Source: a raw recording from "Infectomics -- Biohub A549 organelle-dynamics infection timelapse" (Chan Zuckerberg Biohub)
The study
Live A549 human lung adenocarcinoma cells carrying fluorescent reporters are filmed in 3D on a combined label-free and light-sheet microscope (Mantis), with or without virus, to collect organelle and infection dynamics. For this marker the archive has 16 Zika fields (MOI 5, well B4) and 4 uninfected fields (well A4). Fields of one well may overlap and are not independent replicates.

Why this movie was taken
It is one Zika field from that collection, not chosen for what it shows, and may be uneventful. Left panel: green is G3BP1, a cytosolic protein that gathers in stress granules; magenta is pAL17, a viral infection reporter. From general knowledge, not the record, such flavivirus sensors are anchored in the endoplasmic reticulum and move into the nucleus once the viral protease cuts them. Right panel: label-free phase of the same field, one plane. 67 frames, 30 min apart, nominally 3 to 36 h after infection (first-frame time taken from the archive); 0.227 µm per pixel. Fluorescence is a projection that may not span the whole cell depth, shown with gamma 0.7 and fixed contrast; bright parts can saturate. Bleaching, drift and focus were not corrected.

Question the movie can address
Do the distribution and brightness of G3BP1 and of the reporter, and the cells' appearance in phase, change over time, and how does this differ between cells?

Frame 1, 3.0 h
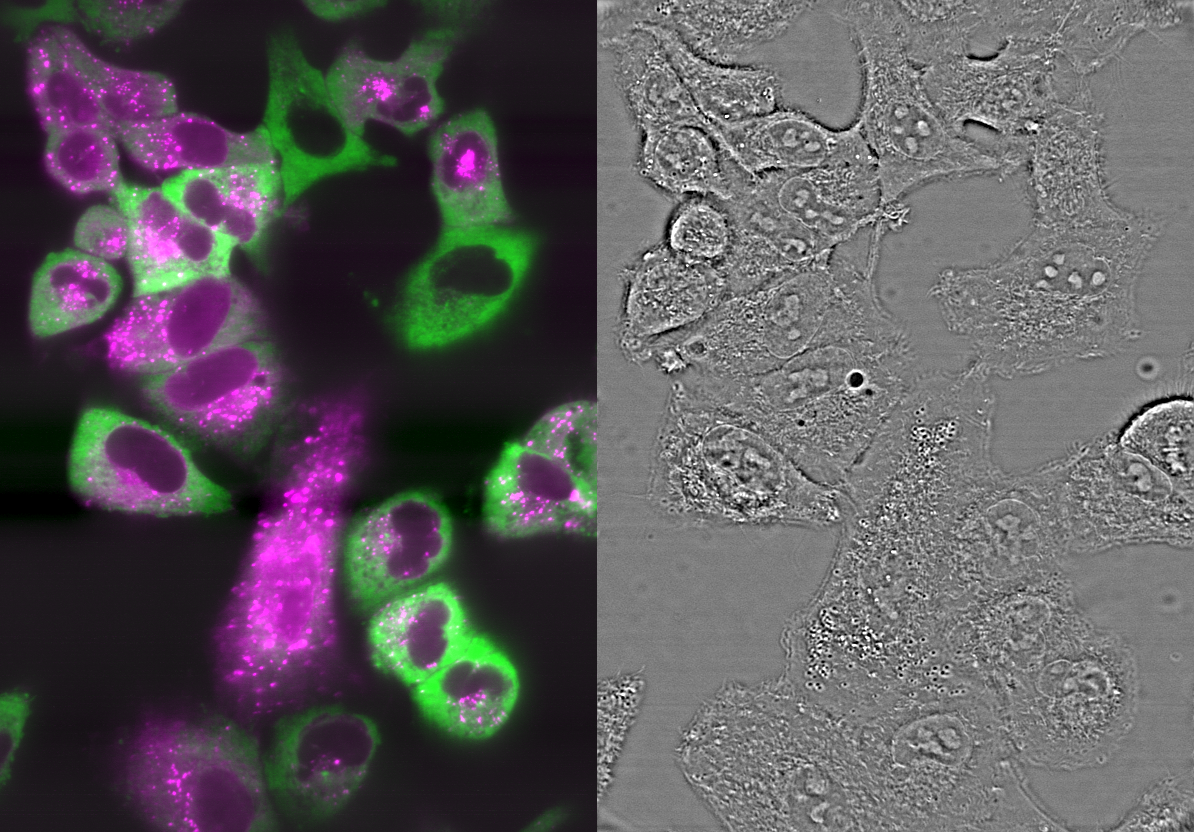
These A549 lung epithelial cells have been exposed to Zika virus, and the movie asks when each cell shows signs of viral takeover and whether it mounts a stress response. Zika's positive-strand RNA genome is translated at the endoplasmic reticulum into one polyprotein, which the viral NS2B-NS3 protease helps to cut. If pAL17 works like similar sensors, that protease would also free it from the ER to enter the nucleus. G3BP1 is normally spread through the cytosol; when translation initiation stalls, it condenses with untranslated mRNA into stress granules. In other studies, flaviviruses often suppress these granules.

At 3 h the cells look unstressed: G3BP1 is diffuse and excluded from nuclei, with no clear granules, and phase shows mostly spread cells with intact nuclei and nucleoli. pAL17 lies mainly in cytoplasmic puncta, often beside the nucleus, probably reporter clustered in or degraded by lysosomes rather than smooth ER. Several nuclei already carry a dim, even signal; this early it is more likely baseline leakage or out-of-focus light than protease activity, so later nuclear gain must be judged cell by cell.

Expression varies widely. One large, flat cell has abundant pAL17 but almost no visible G3BP1, and is packed with refractile granules, perhaps lipid droplets or vesicles, so it cannot report stress granules well.

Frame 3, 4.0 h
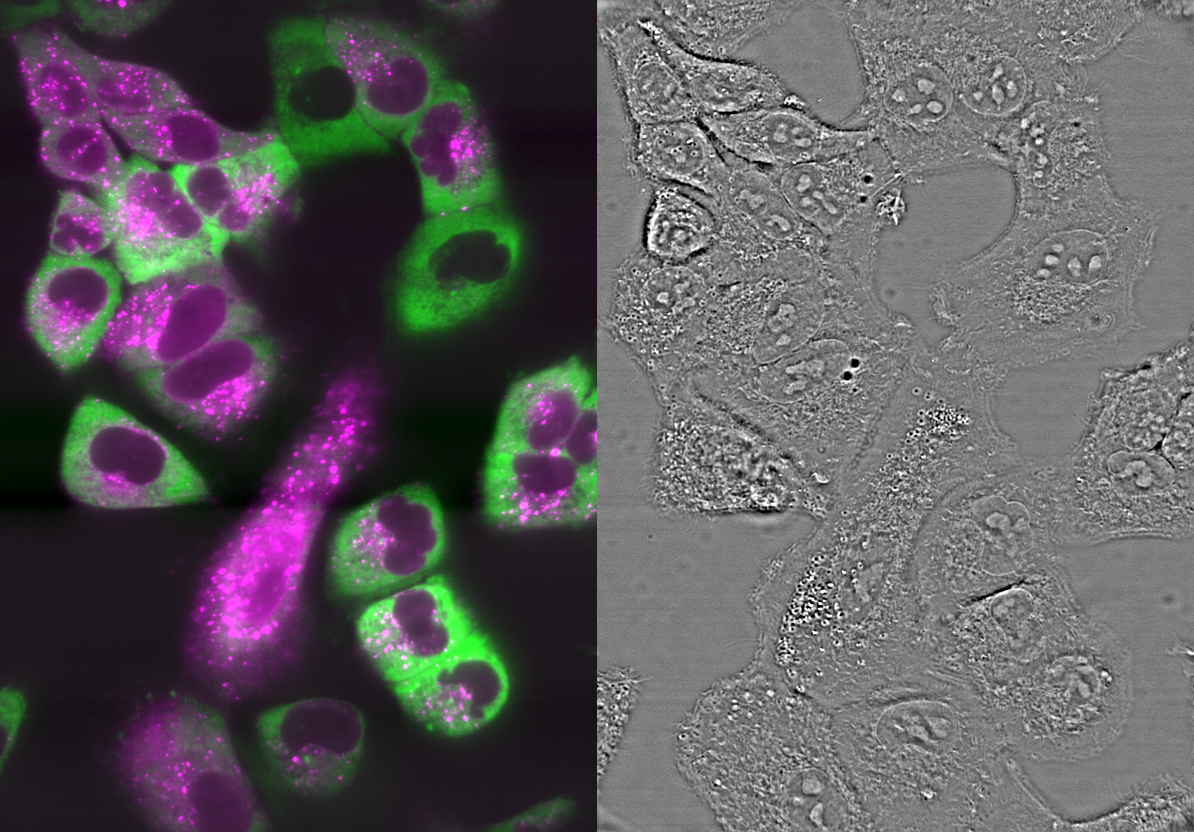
The cells are still growing and moving normally, with no visible takeover by the virus. A rounded cell at the field's edge completes division: it becomes two rounded daughters by 3.5 h, and by 4 h at least one has flattened beside its neighbour with a re-formed nucleus. Pale pAL17 signal fills that nucleus, although the mother's rounded body had no such compartment. This suggests that some reporter is soluble and imported as the envelope re-forms, strengthening the case for baseline leakage, though out-of-focus light could add to it.

Other cells spread too. Two upper cells flatten and close the gap between them, while their compact pAL17 clusters loosen into scattered puncta, probably as organelles redistribute with the changing shape. A small rounded cell and its briefly blebbing neighbour also settle, perhaps after an earlier division. The large, granule-filled cell ruffles at one margin and shifts position.

G3BP1 remains diffuse, without clear stress granules; its dimming in the spreading upper cell probably reflects thinner cytoplasm rather than protein loss.

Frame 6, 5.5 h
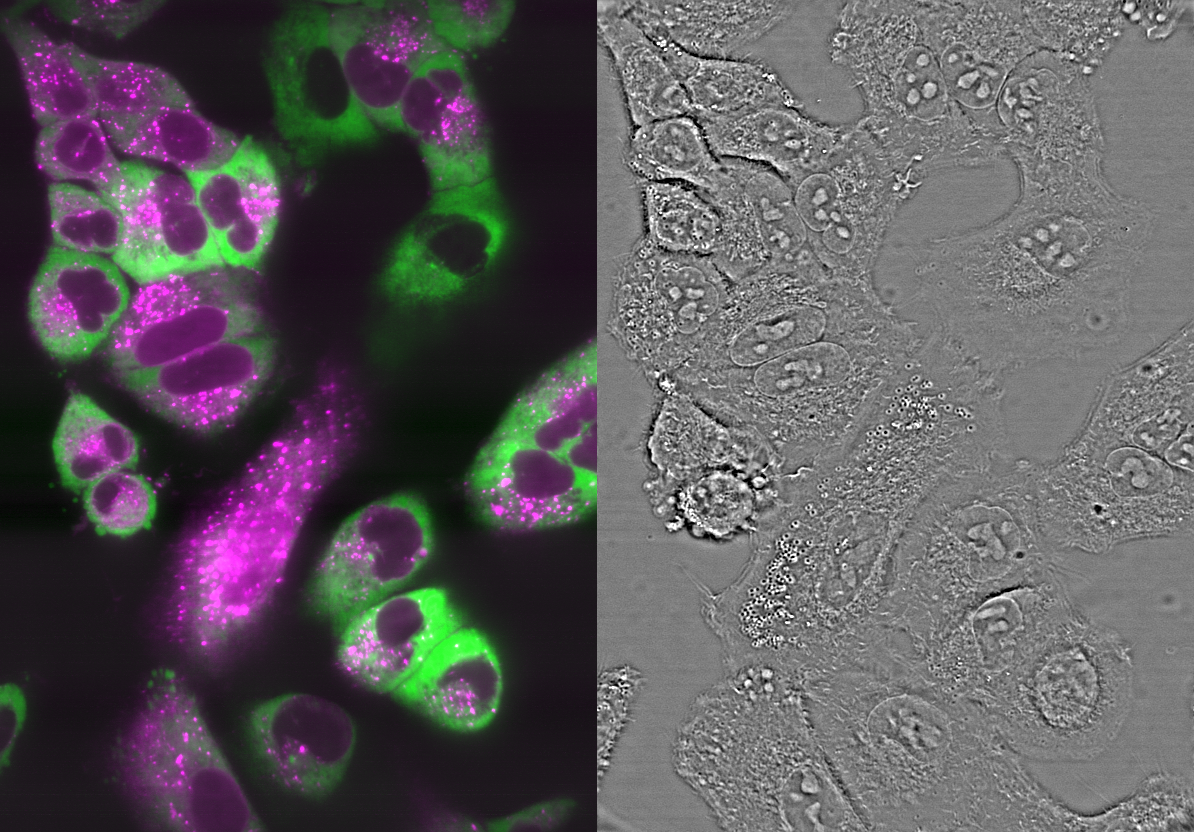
A second cell divides, so mitosis still proceeds without visible viral arrest. The triangular cell near the left edge of the field rounds by 4.5 h, has split by 5.0 h, and by 5.5 h its blebbing daughters have rebuilt nuclei while the upper one begins to spread. In the rounded mother, pAL17 forms a shell around a central area that G3BP1 has entered. This fits nuclear envelope breakdown, with membrane-bound reporter kept out of the spindle region, and suggests that much of it is ER-attached rather than only in puncta. Both daughters' nuclei regain a pale pAL17 signal, again favouring some baseline import. The puncta beside them at 5.0 h may be in shed blebs or a neighbour's process.

The granule-filled cell disperses its puncta and refractile bodies as it changes shape. The right-hand cell of the upper arc thins toward the gap, and its G3BP1 fades there. G3BP1 looks slightly mottled but forms no clear stress granules, and no interphase nucleus convincingly gains pAL17.

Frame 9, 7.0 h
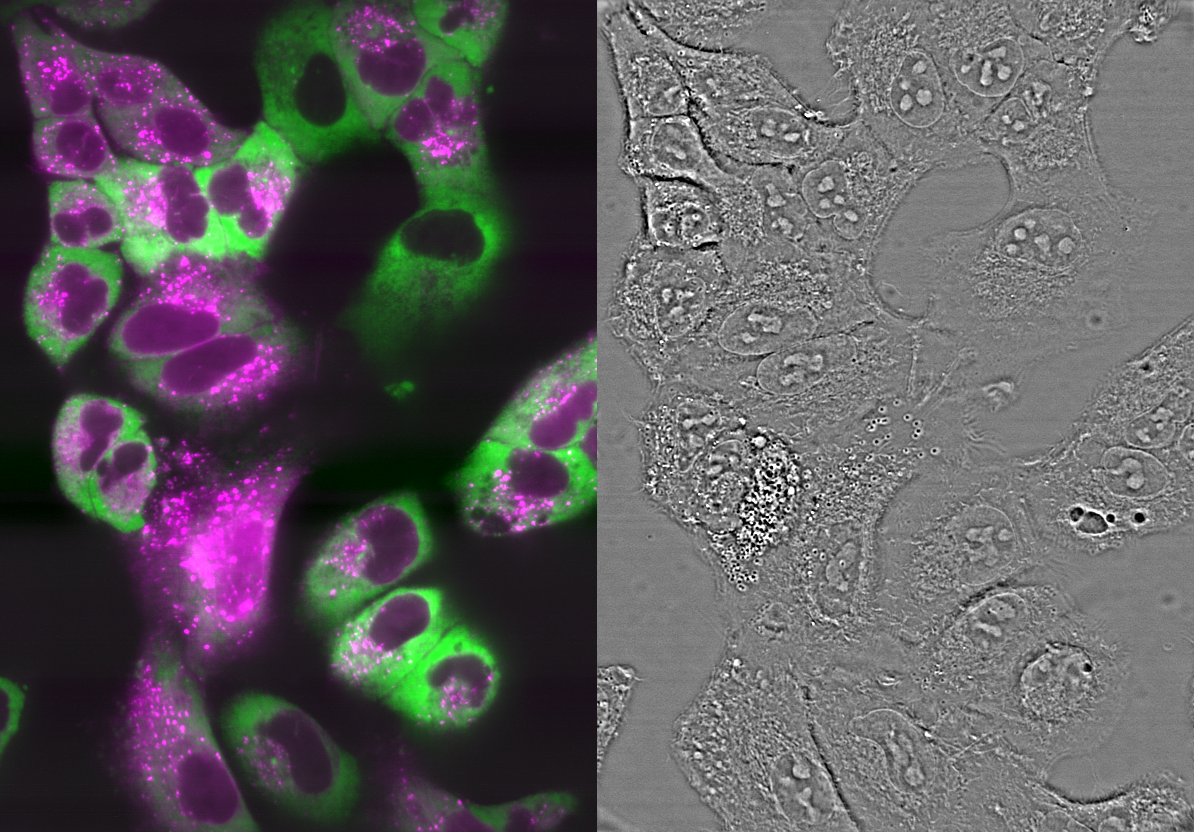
The cells are still remodelling rather than showing clear viral takeover. The granule-filled cell withdraws its long upper extension and spreads toward the newly divided pair, while its refractile bodies collect in a dense mass beside them. Fine pAL17 puncta appear in the same region by 6.0 h and become more prominent, so the puncta noted at 5.0 h more likely belonged to this cell's process than to shed blebs. Its nucleus looks bright, but the compacting cell is probably thicker there, so overlying reporter could explain it.

The new daughters stop blebbing and flatten together by 6.0 h, completing a normal-looking exit from mitosis. In the right-edge group, one cell ruffles along its lower margin at 6.5 h, then holds large vacuoles that exclude G3BP1 at 7.0 h. This order suggests macropinocytosis, though virus-induced vacuolation cannot be excluded. The isolated G3BP1 patch in the central gap coincides with a ruffle-like fold, not a stress granule. G3BP1 otherwise remains diffuse.

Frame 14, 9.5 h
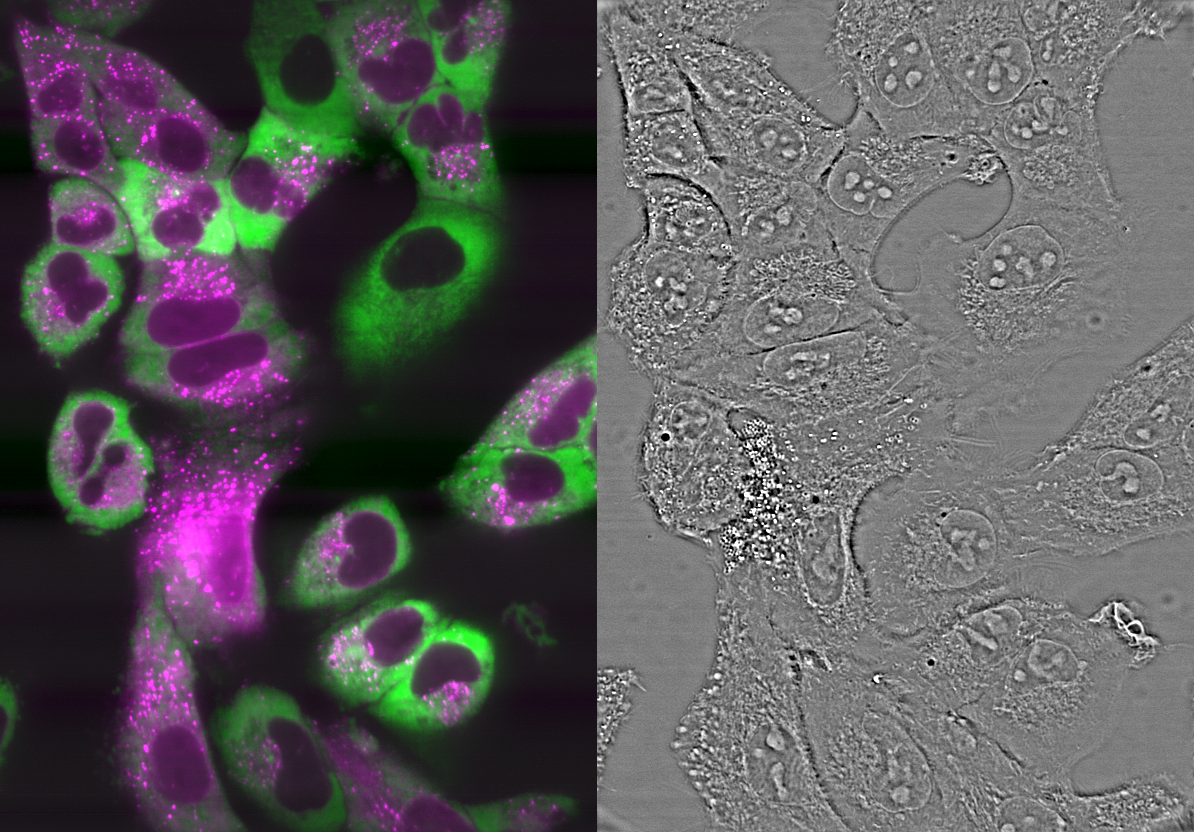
The cells keep ruffling and rearranging, and none yet shows a convincing switch to viral control. In the right-edge cell, the G3BP1-excluding vacuoles shrink to one conspicuous remnant by 8.0 h and are gone by 8.5 h. Such brief vacuoles support macropinocytosis, with the vesicles probably shrinking or fusing with endosomes, over lasting virus-induced vacuolation. A cell bordering the upper gap also ruffles, carries a small vacuole at 8.5 h, and by 9.5 h has extended toward the far side. Another ruffle rises beside the lower pair.

The granule-filled cell's nucleus now stands out with even pAL17 signal, brighter than the cytoplasm below it. Some reporter is therefore probably inside, not merely overlying it. The signal does not climb, so high expression with leakage explains it as well as protease cleavage.

The recent daughters stay pressed together with elongated nuclei side by side, but a thin border runs between them, so cytokinesis has separated them into two cells. G3BP1 still forms no clear granules.

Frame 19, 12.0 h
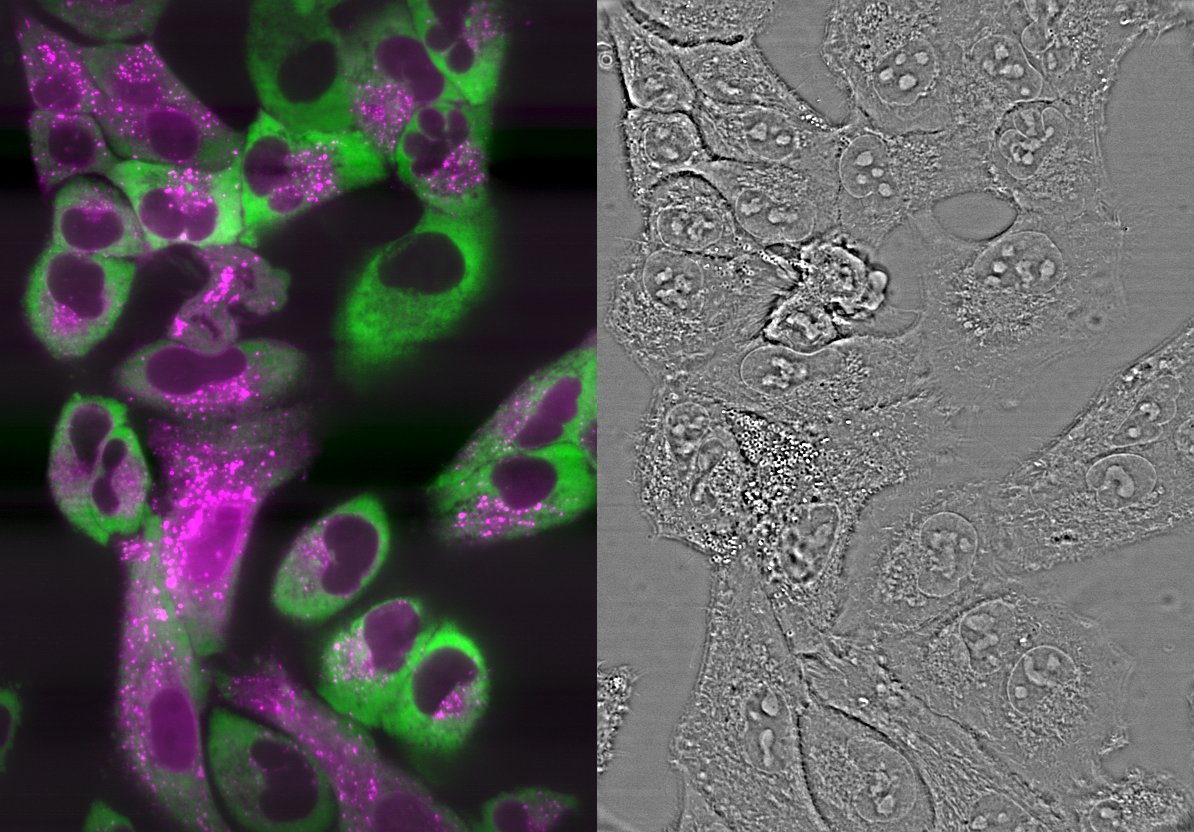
Another cell enters mitosis, so the division machinery still works about 12 h into the infection. The upper cell of the closely apposed central pair detaches from its neighbours and rounds between 11.0 and 11.5 h. Its nucleus is replaced by a central zone containing G3BP1 and ringed by pAL17, again fitting nuclear envelope breakdown with ER-bound reporter kept off the spindle. By 12.0 h it has become two strongly blebbing, connected bodies, probably daughters in cytokinesis. The blebbing is vigorous enough that death during division remains possible; respreading with rebuilt nuclei would rule it out. Its partner stays in interphase.

The cells bordering the upper gap keep spreading, and phase shows their thin margins now meeting around a small oval opening. The granule-filled cell loosens its dense refractile mass, and its nucleus emerges more crisply as the overlying pAL17 thins, so this is better visibility, not demonstrated import.

A first hint of reporter import appears in the lower G3BP1-rich pair. The left cell's nucleus now holds about 1.7 times the pAL17 signal of its partner's, after being nearly equal at 9.5 h; the elongated cell's nucleus also rises slightly. Early protease cleavage could explain this, but the gains are small enough for thickness to matter. G3BP1 remains free of stress granules.

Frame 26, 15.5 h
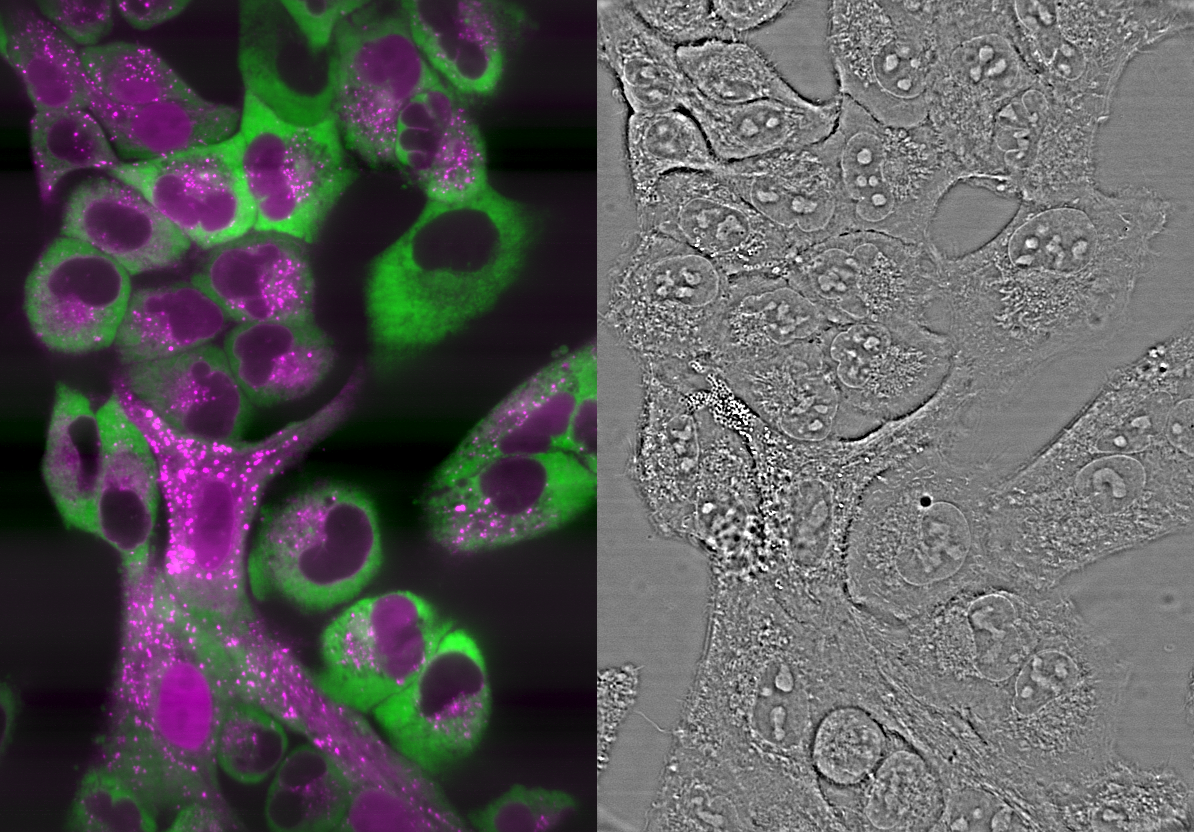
The cells divide in a burst, so 12 to 15.5 h of exposure to virus has not stopped their cycle, while pAL17 begins to fill nuclei in cells that are not dividing. The blebbing pair is respreading with rebuilt nuclei by 12.5 h, which rules out death during division. Their former partner then rounds by 14.0 h. A dark band excludes both G3BP1 and pAL17, fitting a metaphase chromosome plate, and reporter puncta lie on either side. It splits by 14.5 h, and each daughter has puncta beside a new nucleus by 15.0 h. A cell near the lower edge follows, rounding by 14.0 h and splitting by 15.0 h. The granule-filled cell curves around the newest daughters.

Below it, the elongated cell's nucleus more than doubles its pAL17 signal. Smaller gains appear in both nuclei of the upper G3BP1-rich pair and in an upper-left cell, and the left nucleus of the lower pair stays about twice as bright as its partner's. Several nuclei rise together while others stay dim, which favours protease cleavage in individual infected cells over bleaching, focus or a change in one cell's thickness, although no second viral marker confirms it. G3BP1 still forms no stress granules.

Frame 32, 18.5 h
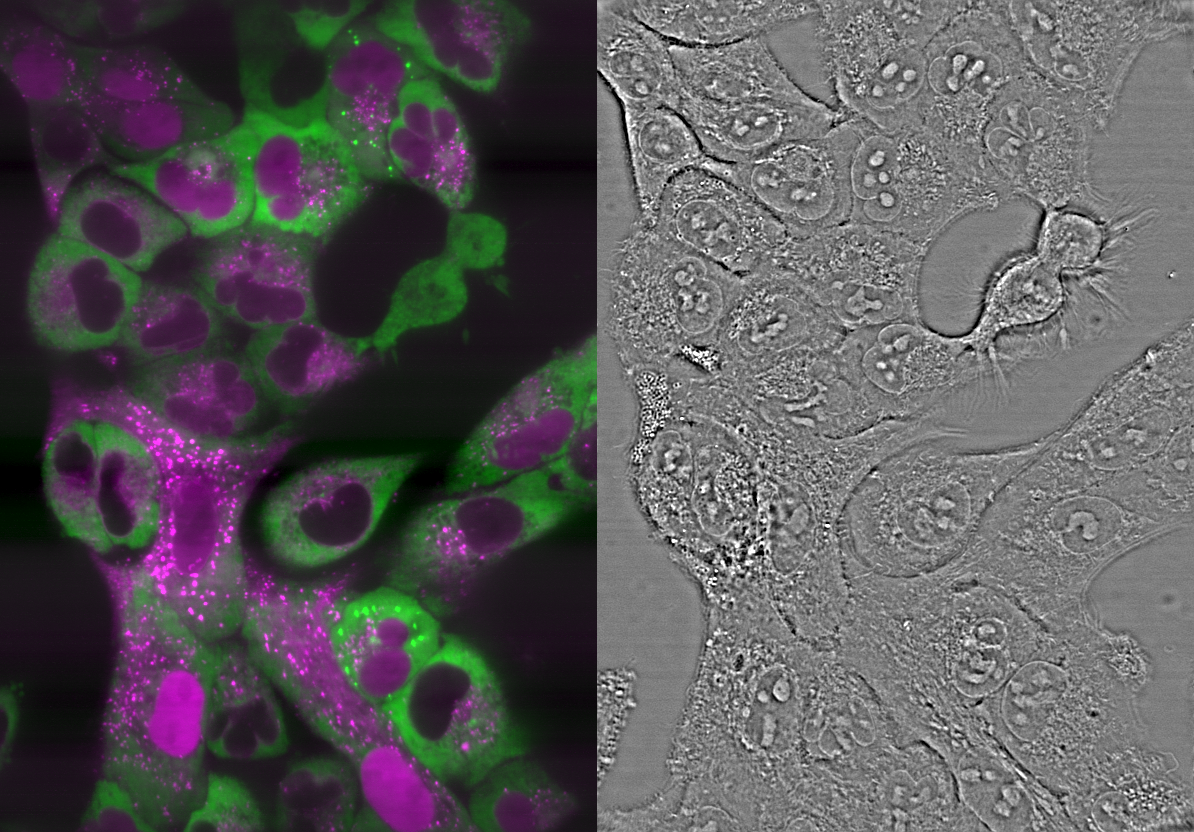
The stress response now begins: two cells condense G3BP1 into discrete foci, the first candidate stress granules, in cells whose nuclei already hold pAL17. They are clearest in the left cell of the lower pair. A compact patch rich in G3BP1 and pAL17 brightens in its nuclear indentation by 16.0 to 16.5 h, as the first foci appear, and by 18.5 h the patch has faded while bright foci surround the nucleus. Because this nucleus gained reporter hours earlier, protease activity seems to come before granules here. ER remodelling at a viral replication site could explain the patch, and sensing of viral RNA by PKR could halt translation and trigger the granules, but both are guesses. Its partner, with a dark nucleus, stays largely diffuse. A cell near the top also carries small foci around a pAL17-filled nucleus.

Reporter import spreads faster than the granules. By 17.5 h the upper G3BP1-rich pair, upper-left cells and one right-edge cell have distinctly filled nuclei. The second elongated nucleus at the lower edge joins the first in strong signal, although its move into view contributes.

Division continues: the G3BP1-rich cell by the upper gap loses its nuclear outline by 18.0 h and becomes two connected bodies with retraction fibres by 18.5 h.

